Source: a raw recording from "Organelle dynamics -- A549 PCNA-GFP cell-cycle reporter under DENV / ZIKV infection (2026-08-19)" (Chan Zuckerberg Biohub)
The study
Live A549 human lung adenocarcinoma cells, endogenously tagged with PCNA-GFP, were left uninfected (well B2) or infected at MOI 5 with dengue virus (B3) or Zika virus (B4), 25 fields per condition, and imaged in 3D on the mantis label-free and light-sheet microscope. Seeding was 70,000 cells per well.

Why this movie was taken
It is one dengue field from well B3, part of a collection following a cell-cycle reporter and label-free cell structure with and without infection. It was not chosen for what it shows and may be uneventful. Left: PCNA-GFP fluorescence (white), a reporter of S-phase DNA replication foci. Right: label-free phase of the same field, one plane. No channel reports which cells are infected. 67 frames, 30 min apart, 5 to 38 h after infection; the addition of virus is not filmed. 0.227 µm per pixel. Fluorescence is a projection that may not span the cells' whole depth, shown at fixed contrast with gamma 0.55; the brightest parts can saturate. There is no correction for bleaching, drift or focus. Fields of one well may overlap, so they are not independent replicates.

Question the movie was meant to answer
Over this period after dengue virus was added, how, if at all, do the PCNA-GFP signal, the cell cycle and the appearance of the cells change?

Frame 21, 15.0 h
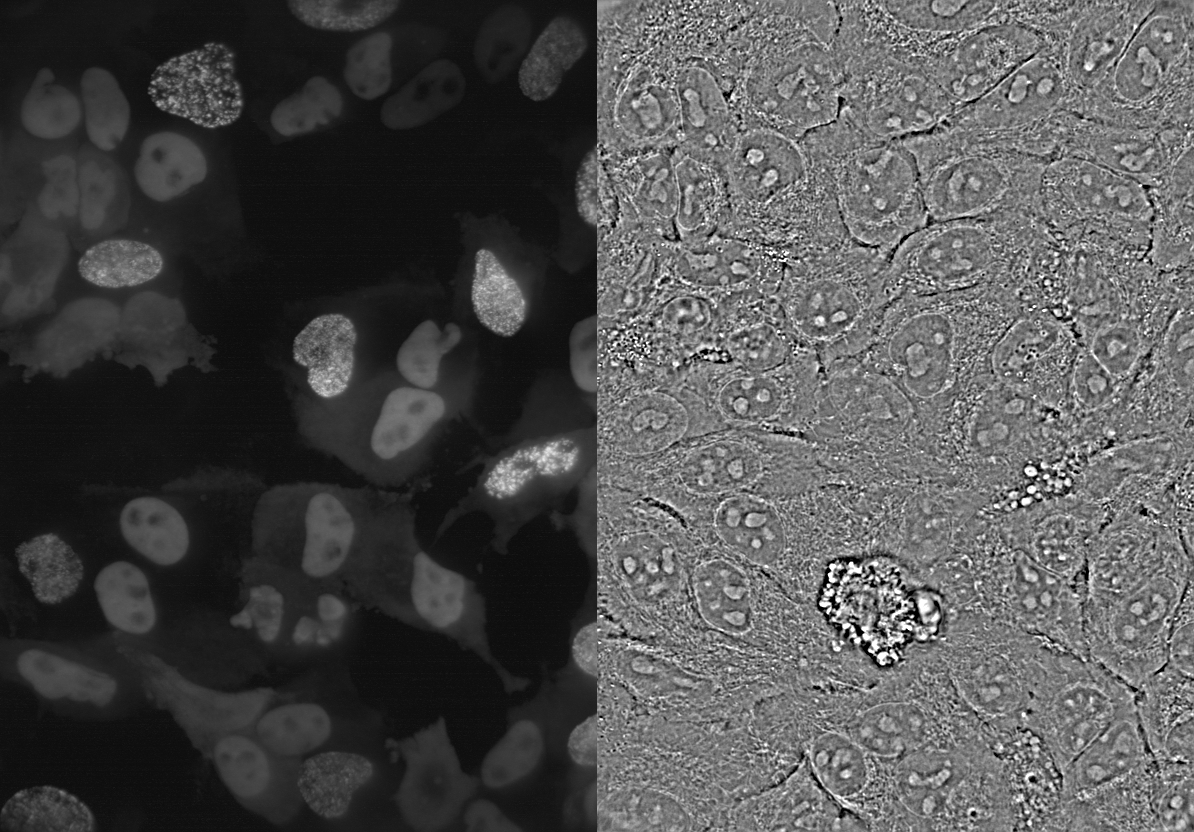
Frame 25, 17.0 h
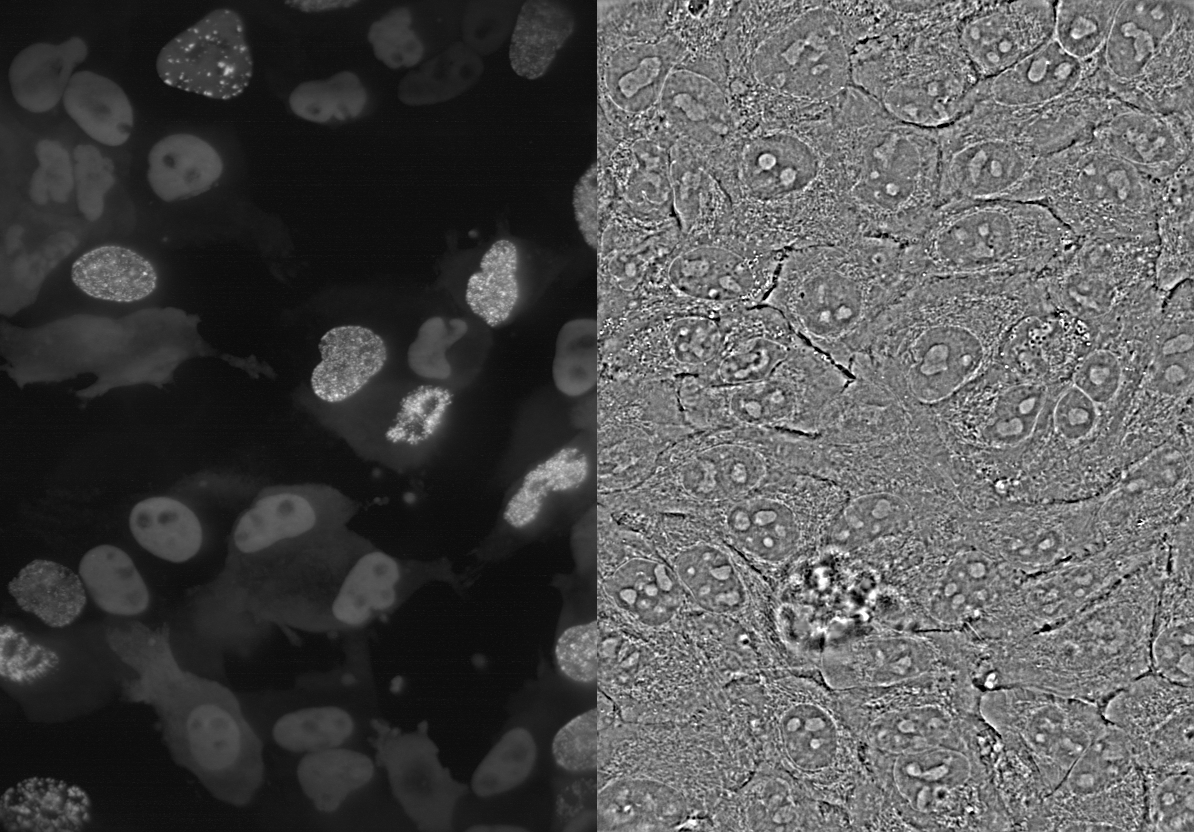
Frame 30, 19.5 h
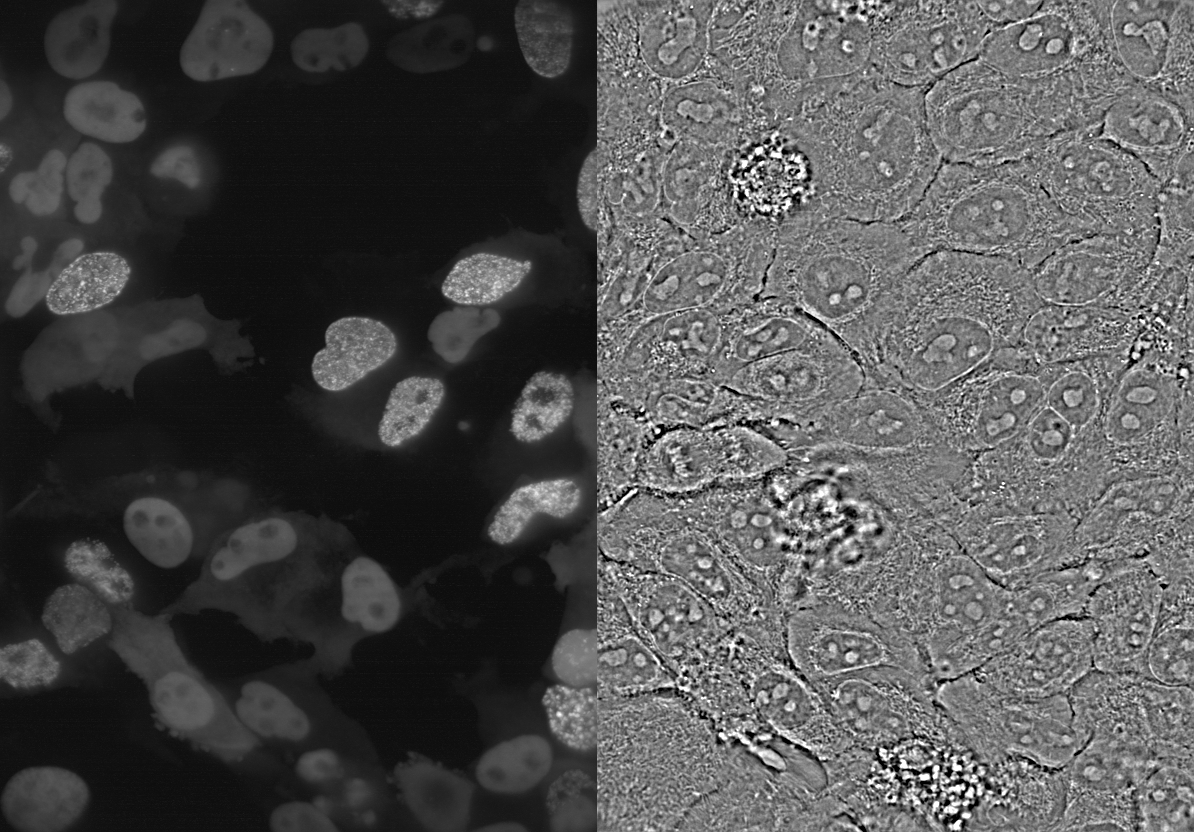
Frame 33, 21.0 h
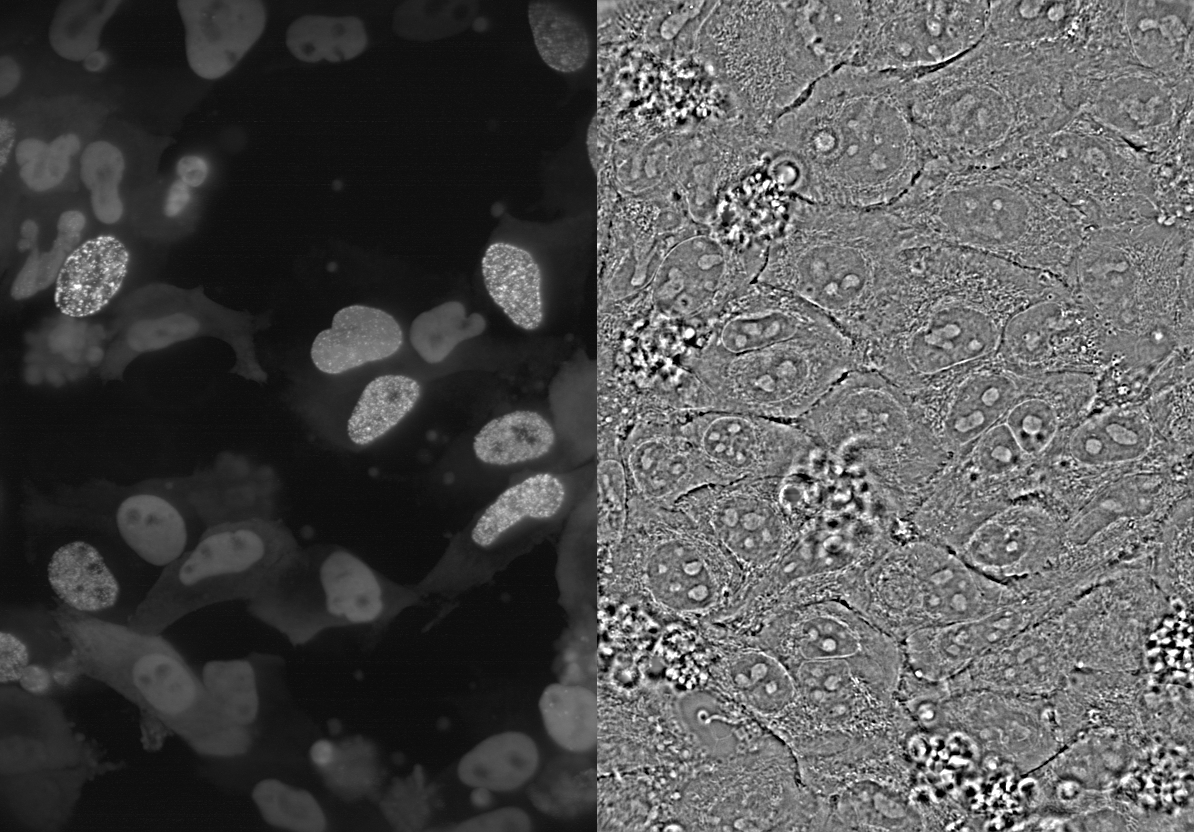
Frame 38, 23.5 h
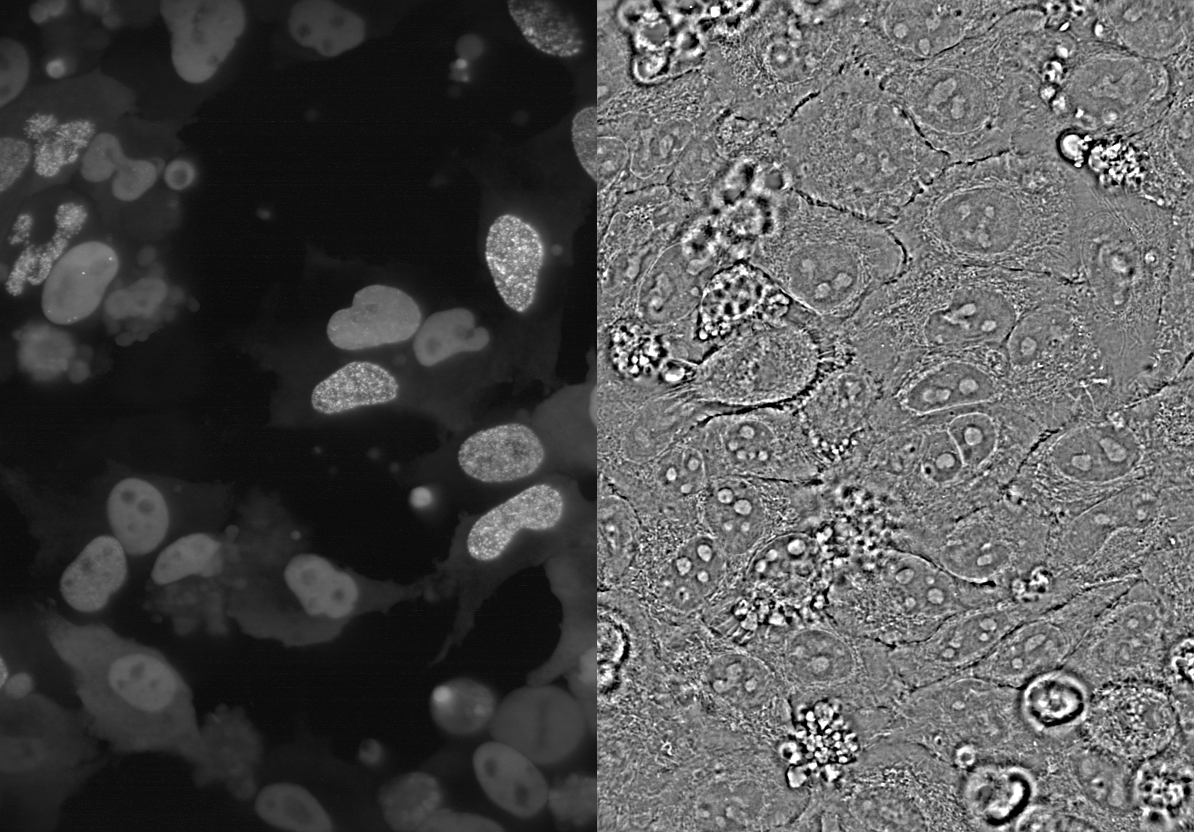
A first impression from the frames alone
Later-dividing cells seem to keep PCNA in the cytoplasm for many hours after mitosis. Seen: daughters of the 5.5-6 h divisions show PCNA concentrated in the nucleus again by about 8.5 h. A spread cell where the 13.5 h daughters settled still has broad cytoplasmic PCNA and a weak nucleus many hours later, and a cell there blebs by 23.5 h. Flat cells at lower right and upper left, where the 24 and 26 h divisions occurred, still carry strong cytoplasmic PCNA near 38 h. Established: PCNA normally re-enters nuclei soon after envelope reassembly, and flavivirus infection has been reported to damage nuclear pore proteins. Inference: nuclear import or retention of PCNA may worsen with time after infection, which could also delay the next S phase. Some cells already had cytoplasmic PCNA at 5 h, and I infer lineage from position.

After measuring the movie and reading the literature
Slow nuclear PCNA return: dengue cause unproven
Daughters of all four later divisions measured in the dengue well kept much of the replication protein PCNA outside the nucleus for many hours, but daughters of two of seven uninfected divisions did too, so a dengue effect is possible but not shown.

No test here establishes cause: no channel shows which cells are infected, no import reporter was used, and each condition is one well. With that first, this is what is seen.

PCNA, the DNA replication clamp, spreads into the cytoplasm at mitosis and must return to the daughter nuclei. The first reader proposed that in dengue-exposed cells this return worsens with time.

The observation holds. The 13.5, 23.5 and 26 h divisions were followed frame by frame, and the spread cells are their daughters. A 26 h daughter levels off at a nuclear-to-cytoplasmic ratio of 2.2-2.8 to 12 h, a 23.5 h daughter at 2.1-2.5 from 6.5 to 14.5 h, and a 13.5 h daughter reaches 3.5 at 9 h. Daughters of the 5.5 h divisions pass the same values at 2-3 h but go on to 4-6.

The cause is open. Daughters of two of seven uninfected divisions stayed equally low. The clean case is one B2 daughter, at the image edge, whose mother was strongly nuclear yet which remained at 1.3-1.8 up to 11.5 h. The other pair came from a mother with an already bright cytoplasm; both daughters entered S phase 12-15 h after division. So the state does occur without virus.

Yet counts also speak against normal variation as the whole account: 4 of 4 later dengue divisions were below 3 at 5.5-10 h, against 0 of 3 early dengue and 2 of 7 uninfected divisions (Fisher p = 0.061 for the last comparison). Earlier, at 3.5-5.5 h, p runs from 0.015 to 0.10 depending on cut and test, with cuts chosen after the fact. Hand placement adds error of the order seen in repeat measurements.

A general leak of nuclei is less likely. Three of three measurable later mothers were strongly nuclear just before dividing, and an interphase cell in the same field remained so at 24.5 and 31 h; a cell in another dengue field, however, was only 3.5-3.9. A defect confined to nuclei rebuilt after mitosis is not excluded.

The projection can lower the ratio where cytoplasm lies above or below a flat nucleus, in any well, and crowding differs between wells; this cannot be tested here. Gamma was undone and the near-black cytoplasm of many controls makes their high ratios imprecise.

The nearest known work is low nuclear PCNA for 8-10 h after mitosis (PMC5464964) and nucleoporin loss in dengue-infected Huh-7 cells (PMC7354628); bulk proteomics of dengue-infected A549 cells found no significant nucleus-to-cytoplasm shift (PMC3966871). What is new is at most a long plateau in some A549 daughters. I give normal variation about 0.5 and a dengue effect about 0.3. The archive's lineage tracks over all fields could decide.

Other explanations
1. Dengue slows nuclear return of PCNA with time after infection, by any route (about 0.3). For: 4 of 4 late versus 0 of 3 early divisions in the same well; published nucleoporin loss in Huh-7. Against: 2 of 7 uninfected divisions equal it. A general leak is less likely: 3 of 3 measurable late mothers (D3, D4, D10) were strongly nuclear just before mitosis (19, and high with C near the floor); D5's mother could not be measured. One interphase cell in the main movie is strongly nuclear at 24.5 and 31 h, another in B3_0132 is 7.6 at 33 h. Against that point, an interphase cell in B3_0078 is only 3.5-3.9 at 27-33 h; its history was not traced.
2. G0-like or stressed daughters with low nuclear PCNA, with or without virus (about 0.15). For: no foci were seen in D4 or D5 in 12-14 h. Against: C1 was slow yet entered S.
3. High PCNA-GFP level (contributory): C1 and D10 have high cytoplasmic signal; C12 does not.
4. Projection overlap (contributory): cytoplasm above or below a flat nucleus lowers N/C. It applies in all wells, but crowding differs between wells; no z data to test it.
5. Wrong lineage: excluded for D3-D5.

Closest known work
PMC5464964 (opened at passages), the nearest for the state itself: endogenous mRuby-PCNA goes to the cytoplasm at nuclear envelope breakdown, nuclear level stays low for 8-10 h after mitosis and falls in quiescence. Differs: no virus; the passages read do not describe prolonged cytoplasmic PCNA in G1.
PMC7354628 (opened at passages), the nearest for the mechanism: dengue and Zika reduce nucleoporins in Huh-7; Nup98 falls at 24 and 48 h. Differs: other cell line; the passages read contain no PCNA or post-mitotic measurement.
PMC3966871 (opened at passages): DENV-2 A549 fractionation proteomics; NUP210 and KPNA2 fall, but no protein significantly decreased in the nucleus while increasing in the cytoplasm. Bulk, so rare daughters could be missed.
PMC5069676, PMC3501000 (not opened; search abstracts): cytosolic PCNA in leukaemia cells and neutrophils.
Left as new: only the long N/C plateau in some A549 daughters; its excess in dengue is unproven.

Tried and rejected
Tests the claim needs but that could not be run: infection marker, import reporter, z-resolved data, and lineages from all 25 fields per condition. Automatic mitosis detection was dropped for montages. In a check several cytoplasm discs sat at edges or outside cells; 13 were moved but not all, giving wide jitter for D4a at 5 and 8.5 h; a re-placement at 10.5 h gave 2.5 again. Rejected placements: Dinter45, Dinter38, Dinter2_57, C12late; D5 mother (disc on a neighbour) and D4a_f51 (disc off the cell) in a check. Dinter53 in a check (6.9) touched the nuclear halo; re-placed, C is near the floor. D11, D13 and C13 were judged by eye only; D13's mother was already cytoplasmic. C9 was 3.2 and 4.2 at 4 h in a check, and 4.6 for the first daughter with another placement in a check, so placement error is sizeable. Ratios above 20 were capped. Folders other3 and other9 were listed but not read, to keep to the five-movie limit. Hand-picked, unblinded; fields of a well may share cells.

